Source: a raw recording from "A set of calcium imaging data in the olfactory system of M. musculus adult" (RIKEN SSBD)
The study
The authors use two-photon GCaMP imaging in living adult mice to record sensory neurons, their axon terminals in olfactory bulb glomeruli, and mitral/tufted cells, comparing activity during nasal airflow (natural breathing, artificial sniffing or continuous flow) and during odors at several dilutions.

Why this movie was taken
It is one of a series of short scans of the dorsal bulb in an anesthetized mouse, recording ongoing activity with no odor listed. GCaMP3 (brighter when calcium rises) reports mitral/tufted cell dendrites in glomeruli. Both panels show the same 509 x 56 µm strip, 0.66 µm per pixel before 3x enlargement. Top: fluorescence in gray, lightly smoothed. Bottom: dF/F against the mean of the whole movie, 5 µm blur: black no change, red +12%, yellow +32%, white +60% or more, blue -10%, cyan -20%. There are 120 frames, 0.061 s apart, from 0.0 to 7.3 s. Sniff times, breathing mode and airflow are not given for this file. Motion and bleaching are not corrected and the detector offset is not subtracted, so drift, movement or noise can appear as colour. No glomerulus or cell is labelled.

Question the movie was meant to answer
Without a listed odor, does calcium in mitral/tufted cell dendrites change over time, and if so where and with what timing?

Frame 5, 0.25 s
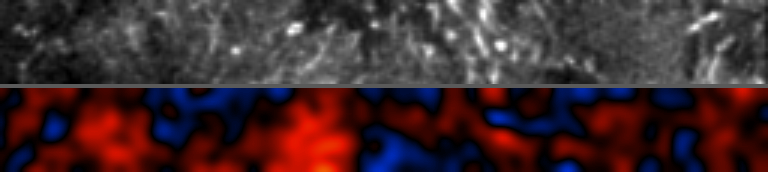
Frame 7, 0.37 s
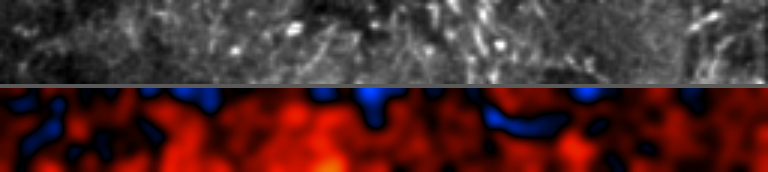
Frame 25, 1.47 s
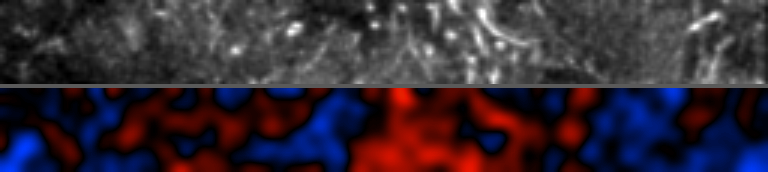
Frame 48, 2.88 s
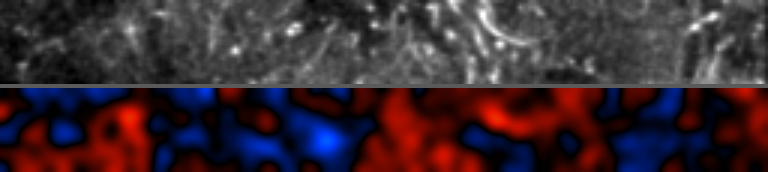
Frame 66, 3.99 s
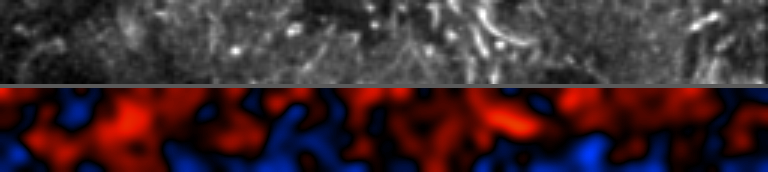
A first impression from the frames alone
A sharp functional border stays in place for 5 s while the contrast across it reverses. Seen: at 0.25 s the territory short of the border is raised and mid-strip is at or below its mean. At 1.47 and 2.88 s the sign is reversed, with mid-strip raised and its neighbour low. At 5.46 s the first territory is raised again up to nearly the same edge. Resting fluorescence shows no border there. Inference: a stable edge with reversing contrast fits two glomerular territories with different inputs. Uniform bleaching or strip-wide brightness change cannot produce it.

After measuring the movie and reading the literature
Neighbouring smell glomeruli keep different time without odor
In one short recording with no odor listed, two touching patches of olfactory-bulb dendrites change almost independently, one mainly swinging 2.8 times per second and the other mainly drifting slowly, across a fixed line that is probably the border of two glomeruli.

The tests that would prove this, an odor or receptor map, a breathing trace and a depth series, cannot be run from these files. What follows is one border in one 120-frame movie, with a similar one in 1 of 2 other usable strips.

The reader's border is real. Left of about 241 µm the mitral/tufted dendrites rise together; right of it another group does; the two barely follow each other (detrended r 0.13, against 0.79 and 0.83 within each side). A scan not told where to look makes this the strongest edge, above all 300 borderless simulations, at 240.6-242.6 µm in 3 of 3 thirds of the movie. The quoted frames have the stated signs. Against it, the scan finds no edge in the top quarter of rows, although a seed map does.

Two details change. Contrast reverses often: 9 to 33 times in 7.3 s depending on threshold. And the resting image has a faint dark cleft at 242 µm, though 8 other dips are deeper.

The right side is dominated by a 2.83 Hz rhythm, 75% of its power in that band; the left by fluctuations below 1.5 Hz. The left carries the rhythm too, at 1.7% against 6.1%, with a steady phase difference of about 67 degrees. Near-independence suffices for the reversals. Breathing or airflow as the cause is inference.

Could processing have made it? Blur could soften but not place such an edge; the borderless simulations share the movie's spatial correlation. The whole-movie mean sets which frames look raised, but not the correlations. Dimming of about 10% is removed without losing the edge. Two other strips show no edge at this column. The movie is not a time excerpt with splices that I could detect; adjacent frames differ evenly. Sideways motion is 0.1-0.2 µm. One measurement went against me: a defocus-like term in the right territory follows the 2.8 Hz rhythm above background. It may reflect unequal calcium in fine processes and neuropil, but focus change could contribute to the rhythm. It does not explain the left side's slow signal.

File 51 has a sharper border at 358 µm on a visible cleft, rhythmic on one side and slow on the other; file 15 has none above chance.

I support two neighbouring glomeruli at about 85%. The nearest paper I opened, PMC7378796, already shows odor-free sniff locking of unequal strength and phase; only this example is new. The possible slow link to a distant territory failed correction (p 0.17) and is withdrawn.

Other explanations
1) Breathing-related focus or position change (8% as main source of the R rhythm): for - a defocus regressor in R has amplitude 0.047 at 2.83 Hz against a background maximum of 0.019 (L 0.007, background 0.014) and r 0.35 with R's dF/F; x-shift has 0.08-0.09 µm at 2.8 Hz on both sides. Against - that regressor redistributes light rather than adding much net light, and would also arise if fine processes and neuropil carry different calcium; lateral shifts are similar in L and R while fluorescence rhythm is 1.7% and 6.1%. Axial motion was not measured. It would not explain the slow, uniform left signal or near-independence after the rhythm is removed.
2) Bleaching or strip-wide change (<1%): strip falls about 10%, but the edge survives detrending and strip-mean removal.
3) Noise or smoothing (<1%): 0 of 300 borderless simulations reach it.
4) Fixed scanner/display column (<1%): no edge at 241 µm in 2 of 2 other strips.
5) One glomerulus with subdomains, or a glomerulus beside a dendrite bundle (7%): not excluded without odor or receptor maps.
6) Lateral inhibition as main cause (<5%): correlation is weakly positive, not negative.

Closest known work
PMC7378796 (opened), nearest: two-photon GCaMP6f without odor; under anesthesia 90.2% of 215 sensory-axon glomeruli, 67.5% of tufted and 17.8% of mitral cells lock to sniffing by inhalation-triggered average, with differing phase. Same: odor-free rhythm of unequal strength and phase. Differs: sniff recorded; axons and somata, not borders between dendritic territories. Left as new: only this example of adjoining dendritic territories.
PMC13116878 (opened): glomerulus-specific basal calcium, similar within a glomerulus, partly airflow-driven. Differs: awake, slow Twitch-2B ratio map, mixed cell types.
PMC3610170 (opened): mitral/tufted imaging, sniff-driven changes during clean air. Differs: odor-centred, global analysis.
PMC6397951 (abstract only): glomerulus-specific odor-onset latencies in juxtaglomerular cells.
PMC3166066 (abstract only): source of spontaneous bulb activity in rat.
Iwata et al. 2017: not opened.

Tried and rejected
Slow coupling between 197-235 and 400-456 µm: beat every simple circular shift, failed the corrected test (p 0.17). Borders near 99 and 378-404 µm: below the null; 195 µm is at it (0.20 against null maxima 0.22 and 0.19), 457 µm is above it. Spatial ICA maps were on the wrong display scale and not used. First local-motion attempt failed on a software argument, replaced by gradient regression with injected shift recovered as 0.47-0.49 of 0.5 µm. Antagonism or one shared delayed signal: no lag from -8 to +8 frames gives strong coupling. Frequency depends on the stated 0.061 s period; the record says most strips were scanned at about 28 Hz.

